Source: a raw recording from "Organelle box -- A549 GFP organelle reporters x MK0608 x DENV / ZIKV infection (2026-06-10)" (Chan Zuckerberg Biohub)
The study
Live A549 human lung adenocarcinoma cells, each well with one GFP organelle marker and one mCherry virus reporter, are filmed with or without dengue or Zika virus, in MK-0608 (an inhibitor of viral genome replication) or its solvent DMSO.

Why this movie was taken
It is one of 16 fields of the Zika plus MK-0608 (30 uM) condition with this marker; the others are Zika with DMSO, and uninfected with either. It was not picked for what it shows. Top left: GFP-TOMM20, mitochondrial outer membrane (maximum projection, perhaps not the cells' whole depth). Top right: label-free phase, one plane. Bottom left: mCherry pAL17, a Zika translocation sensor; from general knowledge, such sensors sit in the endoplasmic reticulum and enter the nucleus once cut by the viral protease. Bottom right: merge, GFP green, mCherry magenta. Spinning-disk confocal, 0.352 µm per pixel. Four frames, at 0, 6, 12 and 18 h after the first; filming began a few hours after virus was added, dose not given. Cells can move, divide or detach unseen between frames. Contrast is fixed, gamma 0.7; bright parts can saturate. Bleaching, drift and focus are uncorrected.

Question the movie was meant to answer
With virus and drug both present, what happens over 18 h to the mitochondria, the sensor's location and the cells?

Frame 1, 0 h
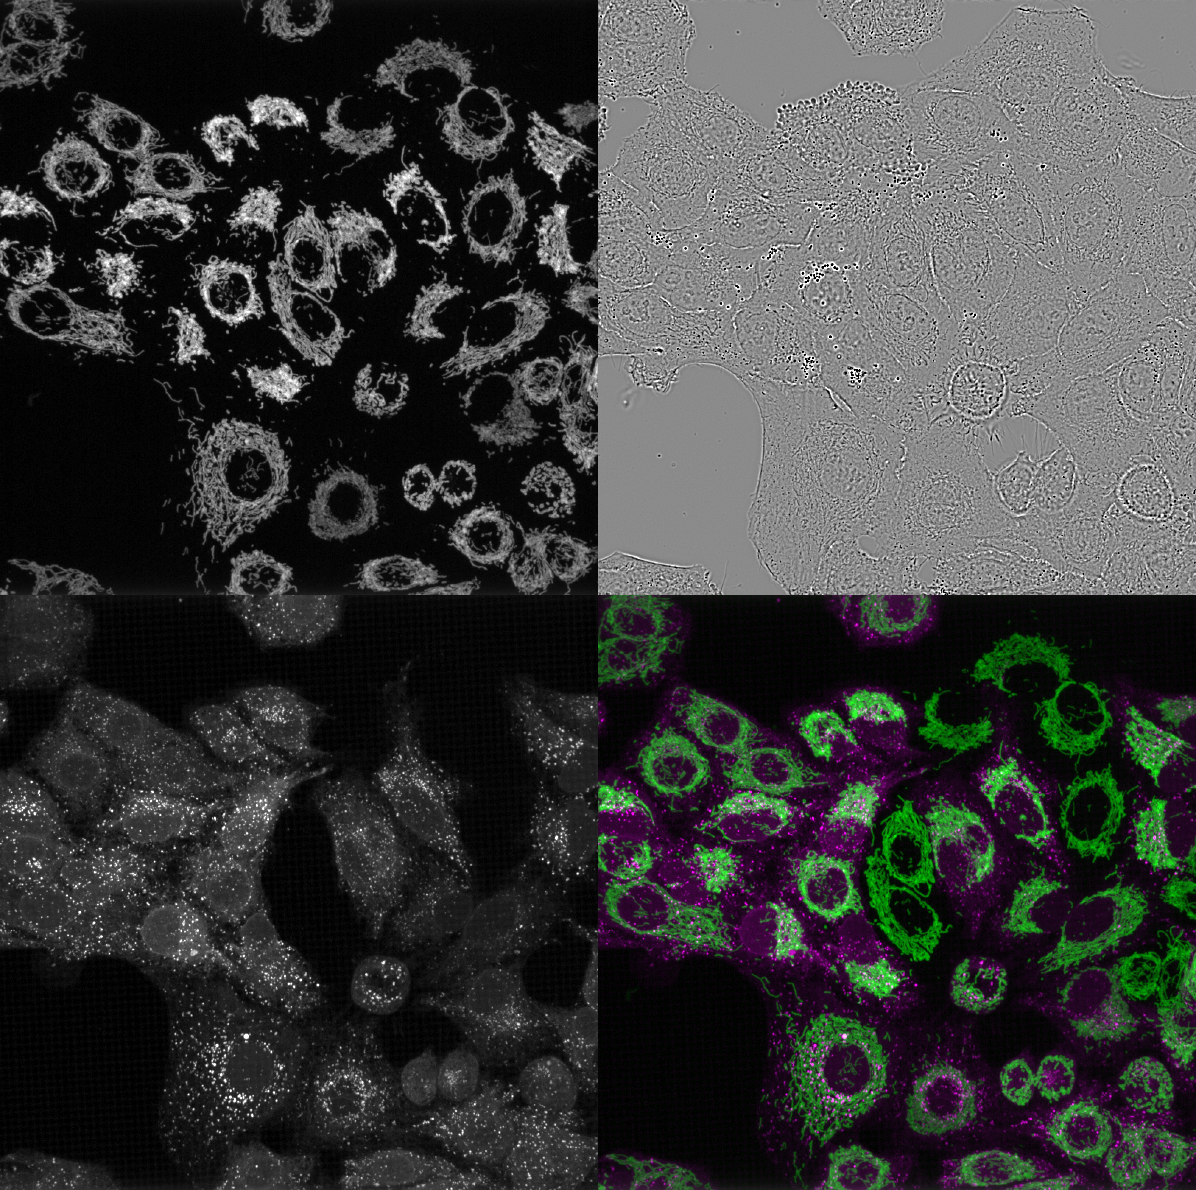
These A549 lung carcinoma cells each carry two readouts. GFP-TOMM20 marks the mitochondrial outer membrane, whose network is continually remodelled by fusion, fission and transport along microtubules. The pAL17 sensor should sit in the endoplasmic reticulum until the Zika protease NS2B-NS3 cuts it and frees mCherry to enter the nucleus. An incoming genome can be translated directly, but abundant protease normally requires RNA replication. MK-0608, a nucleoside analogue that blocks the viral polymerase, should therefore keep the sensor uncut, and the movie tests whether it does and whether cells stay healthy.

The culture now looks viable and proliferating: spread cells form a nearly continuous sheet with open edges, a few rounded cells are probably in mitosis, and one small, touching pair appears to have just divided. Most mitochondria are threads wrapped around the nucleus, while some cells hold shorter, denser ones clustered to one side, a variation that need not be viral. The sensor fills the cytoplasm with bright puncta, possibly aggregates or lysosomal mCherry, and several cells barely express it, so they cannot report infection. Most nuclei are no brighter than their cytoplasm. A few carry modest signal, which could be early cleavage, baseline leakage or simply cell thickness; this frame shows no widespread sensor translocation.

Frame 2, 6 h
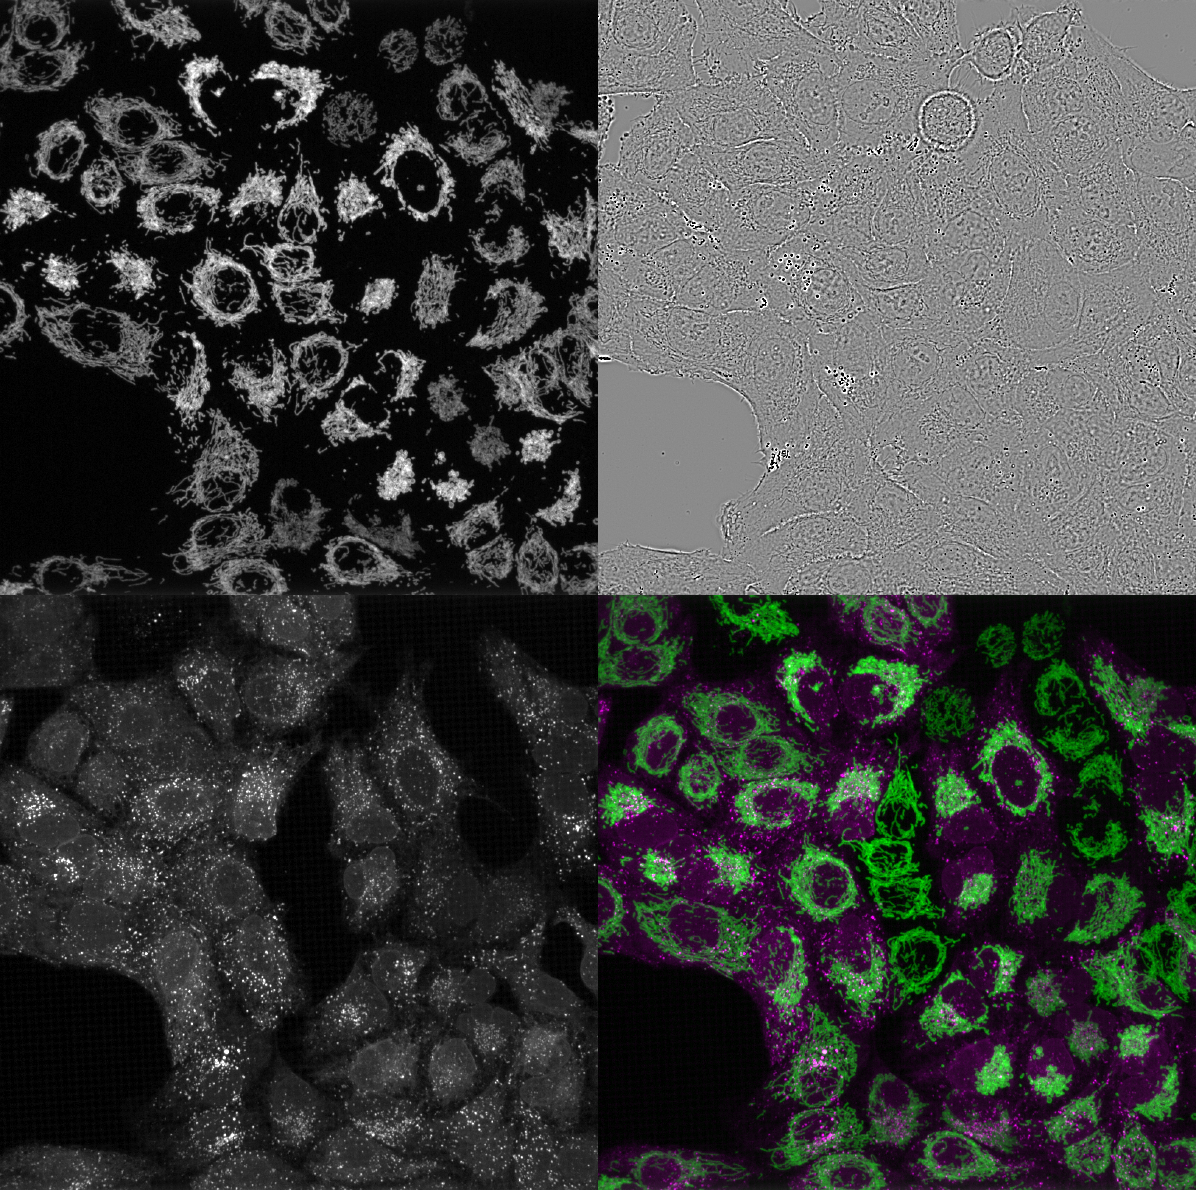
The culture keeps growing, as expected if MK-0608 is tolerated; an uninfected field in the same drug also fills in over this interval. The sheet is more crowded, and cells have covered nearly half of the open space. The rounded cells and small pair seen earlier are gone, probably respread after division. Near the upper edge, a new round cell with mitochondria scattered throughout is probably in mitosis, and a neighbouring round pair has probably just divided. Two adjacent central cells lacking sensor have apparently become four, which suggests both divided, although six hours is too long to track them securely.

Most mitochondria remain threadlike around nuclei. A few small cells hold compact clumps of rounded mitochondria, near where the small pair lay, possibly because they have recently divided or are crowded; local stress or infection is also possible. One cell beside them has a nucleus split into lobes around a cluster of sensor puncta. The sensor remains largely cytoplasmic and punctate. Several nuclei match or slightly exceed their cytoplasm, but strong, widespread translocation is absent: smooth nuclear signal is no more extensive than in uninfected fields, whereas two infected vehicle fields already show three to five times as much. That difference fits replication held down by the drug, though only a few fields were compared.

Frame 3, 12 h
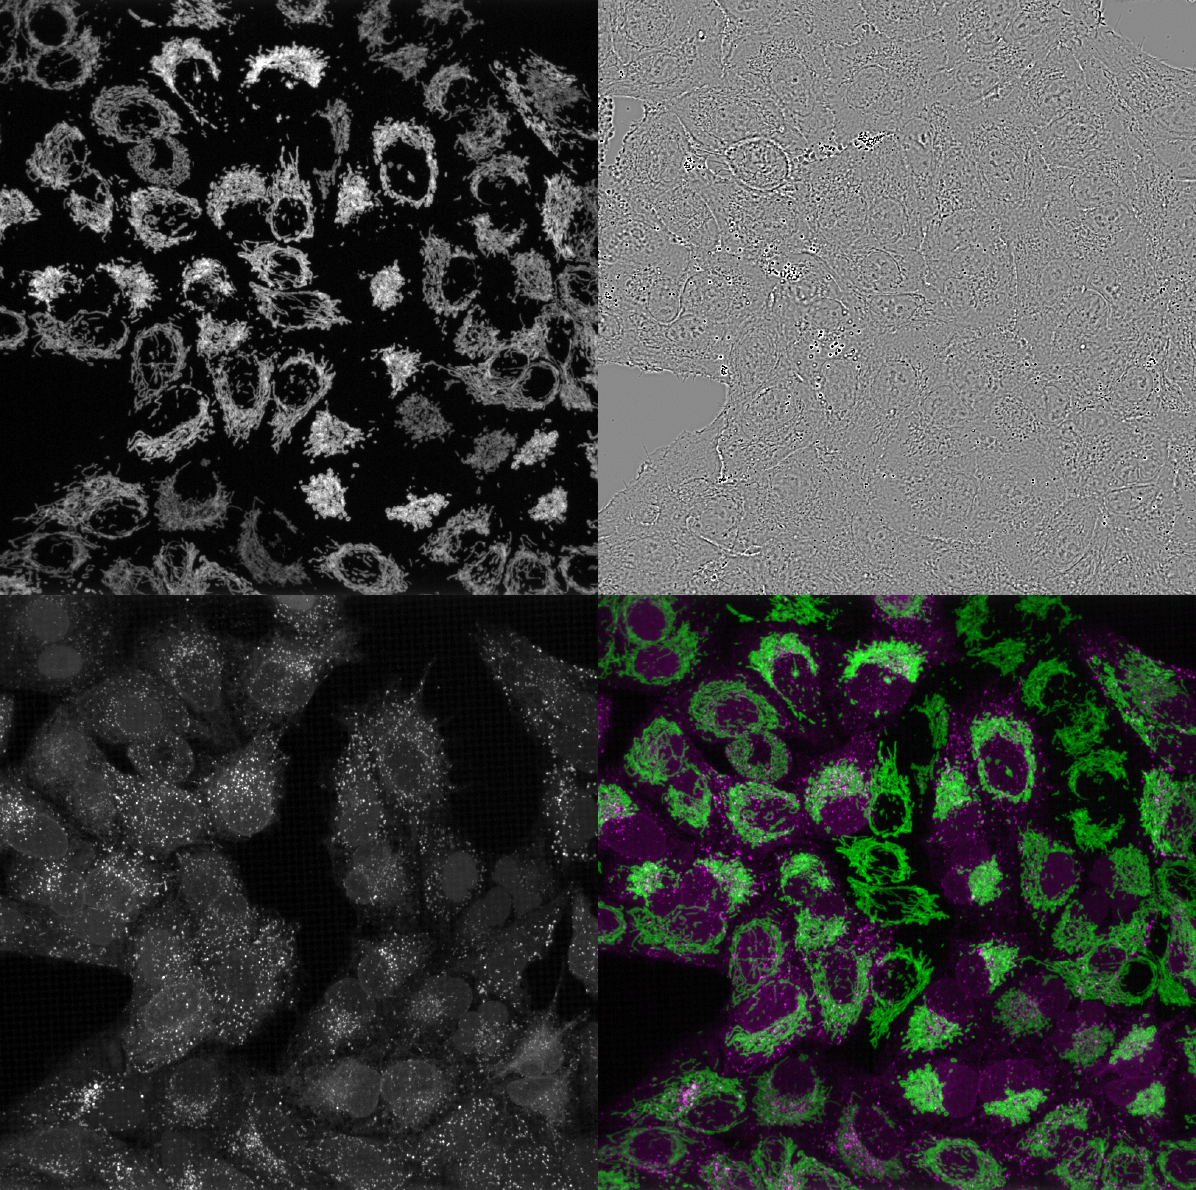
Some cells now have viral protease activity despite MK-0608. About half a dozen nuclei, in a right-central group, a pair in the upper left corner and one at the upper edge, hold smooth mCherry about 1.3 to 2.5 times brighter than their surroundings, as expected if NS2B-NS3 has cut pAL17. More nuclei in the lower right are smoothly filled but no brighter than the sensor-rich region beside them; some were already faintly filled at 6 h. Most other cells keep a cytoplasmic, punctate sensor. Uninfected fields, with or without the drug, show no such rise, so leakage alone is unlikely, while infected vehicle fields show about three to four times as much smooth nuclear signal. Incomplete polymerase block or uneven incoming virus could explain which cells escape.

In the lower right, two smoothly filled nuclei sit beside compact clumps of swollen, rounded mitochondria. Similar clumps were there six hours earlier, which weakens my earlier suggestion of recent division and favours stress or infection. Nearby, a lobed nucleus still bends around clustered sensor puncta. Zika's ER replication compartment is known to indent the nucleus beside it (PMC8699624), so one may be forming here, but that is a guess. Elsewhere, including the central cells lacking sensor, networks remain largely threadlike.

The sheet has spread further into the open edge. The earlier round cells are no longer round, but a new rounded cell in the upper left, with mitochondria throughout, is probably in mitosis; widespread death is not seen.

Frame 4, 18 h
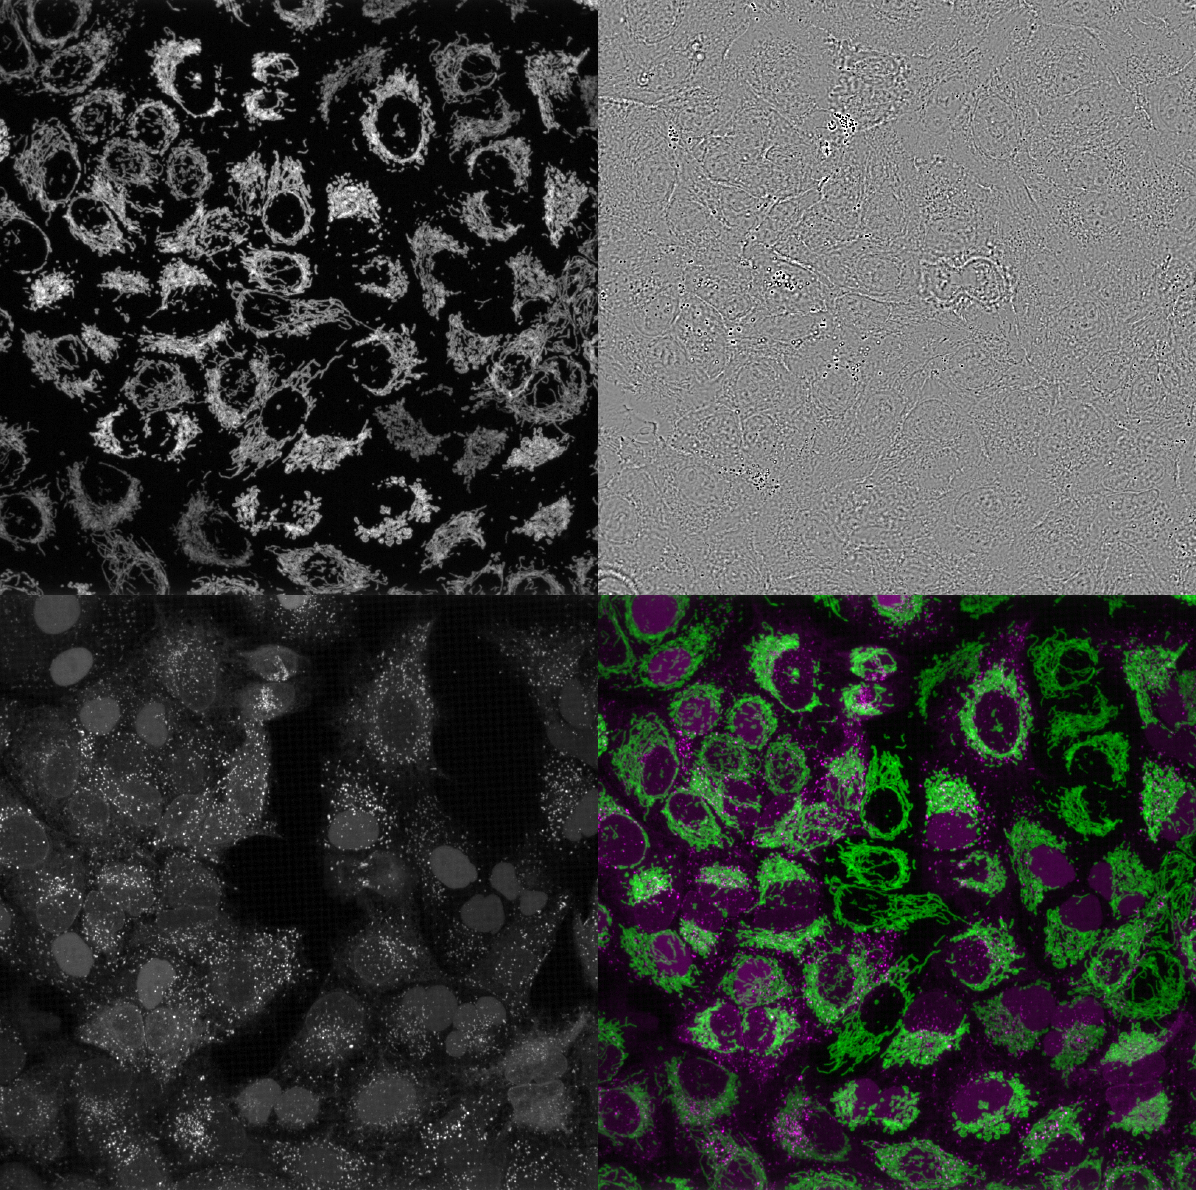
Sensor translocation has spread and strengthened, so protease activity has probably kept rising in a subset of cells despite MK-0608. Well over a dozen nuclei now hold smooth mCherry above their cytoplasm, many at two to five times its level, including several in the left half that were not clearly filled at 12 h; some right-central cells have little cytoplasmic signal left. Uninfected fields stay flat over the same 18 h, which argues against leakage. Infected vehicle fields carry about 1.5 times as much smooth nuclear signal and passed the present level by 12 h, so infection here looks delayed and reduced rather than stopped. Partial polymerase block or later-starting infections could explain this.

Two lower cells keep swollen, rounded mitochondria, but their clumps have loosened and now curve around nuclei. In one, the nucleus is notched into two touching parts, which could be lobing, failed cytokinesis or two daughters; several nearby sensor-filled nuclei are also lobed around clustered puncta, as are many in the vehicle wells, so infection is a reasonable explanation. Translocation does not require swelling: many sensor-positive nuclei have ordinary threadlike mitochondria nearby.

Cells still proliferate: a fresh daughter pair lies near the top, and the open edge has closed. One central cell is contracted and ruffled but pinched at the waist, which favours cytokinesis, although most of its mitochondria lie in one half and a dying cell is not excluded; widespread death is absent.

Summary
These A549 cells carry GFP-TOMM20 on the mitochondrial outer membrane and pAL17, an ER-anchored sensor that should release mCherry into the nucleus when the Zika protease cuts it. Abundant protease normally requires genome replication, which MK-0608 should block. At 0 h the sensor was mainly cytoplasmic and punctate, most mitochondria were threadlike, and the sheet had open edges. By 6 h the sheet was more crowded and had probable mitoses, a few nuclei were faintly filled, and some small cells held compact, rounded mitochondria. At 12 h about half a dozen nuclei clearly exceeded their surroundings. By 18 h well over a dozen did, many two- to five-fold, consistent with rising protease activity in a subset of cells; several filled nuclei were lobed. Swollen mitochondria persisted in two lower cells, while most networks elsewhere stayed threadlike or formed dense perinuclear caps. The sheet closed its open edge, and probable mitoses or daughter pairs appeared in every frame, so the population stayed viable and proliferative without widespread death.

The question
Most mitochondria kept ordinary networks; a minority became clumped or swollen (6 and 12 h), and two such cells' clumps loosened by 18 h. The sensor stayed cytoplasmic in many cells but accumulated in a growing subset of nuclei, faintly at 6 h and clearly at 12 and 18 h. Cells divided and filled the field, with one contracted, pinched cell at 18 h probably dividing. Sampled control fields sharpen this. Smooth nuclear signal stayed flat in uninfected cells with or without drug, so leakage or a drug effect is unlikely. It was already raised at 6 h with Zika plus DMSO; the drug-treated field lagged by roughly six hours and reached about two thirds of the vehicle level at 18 h, and a second field of the same well behaved alike. Beaded, rounded mitochondria looked much commoner with Zika plus DMSO, where some cells also rounded up and blebbed, and rare in uninfected wells, which points to infection rather than the drug. MK-0608 therefore appears to delay and limit infection without stopping it, but with one or two fields from one well per condition this is not a tested effect. In Vero cells the compound lost potency when added after about 10 h of infection (PMC4862633), but when it was added here is not stated.

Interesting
1. Neighbouring nuclei fill together: the upper-left pair brightens at 12 and 18 h, as does a right-central group. Sister cells may have inherited one infection, or virus may have spread locally. The clustering is fairly clear; its cause is unknown. Frequent imaging with lineage tracking and viral RNA staining, with neutralising antibody to block spread, would test this.

2. Some nuclei become lobed around a cluster of sensor puncta, one already at 6 h, before its mCherry was bright. Zika's replication compartment bends the nucleus in other cells (PMC8699624), and lobed nuclei are common in the vehicle wells, so lobing may mark infection that the sensor reports only later. Confidence is moderate, because lobed nuclei can arise otherwise and were not counted. Staining double-stranded RNA and the nuclear envelope would test it.

3. Swollen mitochondria and nuclear sensor are only loosely linked within this field: many filled nuclei have threadlike mitochondria nearby, and the central cells lacking sensor, which cannot report infection, keep long threads. Sensor load alone is an unlikely cause, since sensor-rich uninfected cells also keep threads. Zika fragments mitochondria in retinal epithelial cells by 48 h (PMC7381349), so swelling here may mark advanced infection; my confidence is modest. Scoring mitochondrial shape against viral antigen cell by cell, with a membrane-potential dye, would help.

